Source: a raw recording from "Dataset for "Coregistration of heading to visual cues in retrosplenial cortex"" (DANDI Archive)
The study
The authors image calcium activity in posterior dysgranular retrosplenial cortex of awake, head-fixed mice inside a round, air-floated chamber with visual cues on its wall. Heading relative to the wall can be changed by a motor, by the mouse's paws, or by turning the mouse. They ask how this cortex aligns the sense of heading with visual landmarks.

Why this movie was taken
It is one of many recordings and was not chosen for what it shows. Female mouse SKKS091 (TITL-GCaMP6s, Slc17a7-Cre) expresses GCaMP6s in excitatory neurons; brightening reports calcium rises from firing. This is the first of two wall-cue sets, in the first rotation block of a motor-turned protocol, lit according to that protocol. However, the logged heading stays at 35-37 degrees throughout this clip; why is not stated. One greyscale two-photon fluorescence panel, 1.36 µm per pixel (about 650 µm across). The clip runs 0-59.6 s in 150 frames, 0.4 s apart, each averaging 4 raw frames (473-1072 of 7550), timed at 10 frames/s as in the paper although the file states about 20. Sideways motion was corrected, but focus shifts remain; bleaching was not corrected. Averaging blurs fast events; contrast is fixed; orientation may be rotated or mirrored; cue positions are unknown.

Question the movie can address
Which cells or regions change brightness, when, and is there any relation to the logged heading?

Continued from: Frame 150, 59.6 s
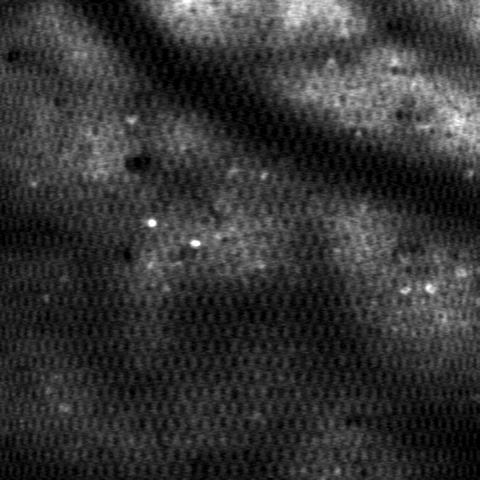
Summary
Excitatory retrosplenial neurons are thought to combine an internal heading sense with visual landmarks; here GCaMP6s reports their calcium while logged heading barely changes. Most of the population stays dim, and a few cells probably fire separately. A neuron near the far edge of the tissue is bright from about 7 to 17 s and again, with pauses, until the mid-50s. In the patch on the near side of the main vessel shadow, somata probably burst in turn, around 5, 24-27, 35 and 42-47 s; one bursts at 45.6 s and again at 53.6 s. A soma in distant dim tissue is weakly active early and around 38-42 s, then jumps at 51.6 s. Three times many cells brighten together: strongly at 47.2-47.6 s, when the neuropil rises by about a fifth, and weakly at 53.2-53.6 and 56.0 s. The brightest central neuron dips at 25.6-26.8 and 46.0-46.8 s and fades from about 54 s. Steep rises far outnumber steep falls, and small dark spots keep their pattern, so firing explains most changes better than depth shifts. Shifts of a few micrometres remain possible.

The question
Partly answered. The movie shows which cells change and when: the far-edge neuron (14.4 s against 0.0 s), several near-side patch somata (44.8 and 53.2 s), the distant soma (53.2 s), many cells and the neuropil (47.6 s against 46.8 s) and the brightest central neuron (53.2 against 59.6 s). It does not prove that each change is firing, because there is no calcium-independent label. The relation to heading cannot be tested: the log stays at 35-37 degrees, so there is no range over which to compare activity. The changes occur without a logged turn, so a turn is not needed for them, provided the log is right. They neither support nor exclude head-direction tuning in these cells.

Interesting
1. At 47.2-47.6 s neuropil and many somata brighten together, and the somata fade over about two seconds. Movement or arousal of the mouse might recruit them, independently of heading. Another recording from this mouse, with the chamber turning, shows a larger shared rise. Moderately sure that firing contributes; the neuropil falls quickly enough that slight displacement may add to it. Paw, running and pupil recordings alongside a red reference channel would separate the two.

2. The brightest central neuron fades from about 54 s with a half-time near a second, while neighbours about 35 and 95 µm away stay bright. It probably ended prolonged firing, so its earlier brightness was not just excess indicator. Moderately sure; local tilt could contribute. A volumetric recording with a calcium-independent red label would test this.

3. Near-side patch neurons brighten in a staggered order, which could reflect local recurrent connections or inputs arriving at different times. Low confidence, since vessel shadows leave this patch easier to see. Repeated sequences, compared with time-shuffled traces from motion-corrected volumes, would test it.

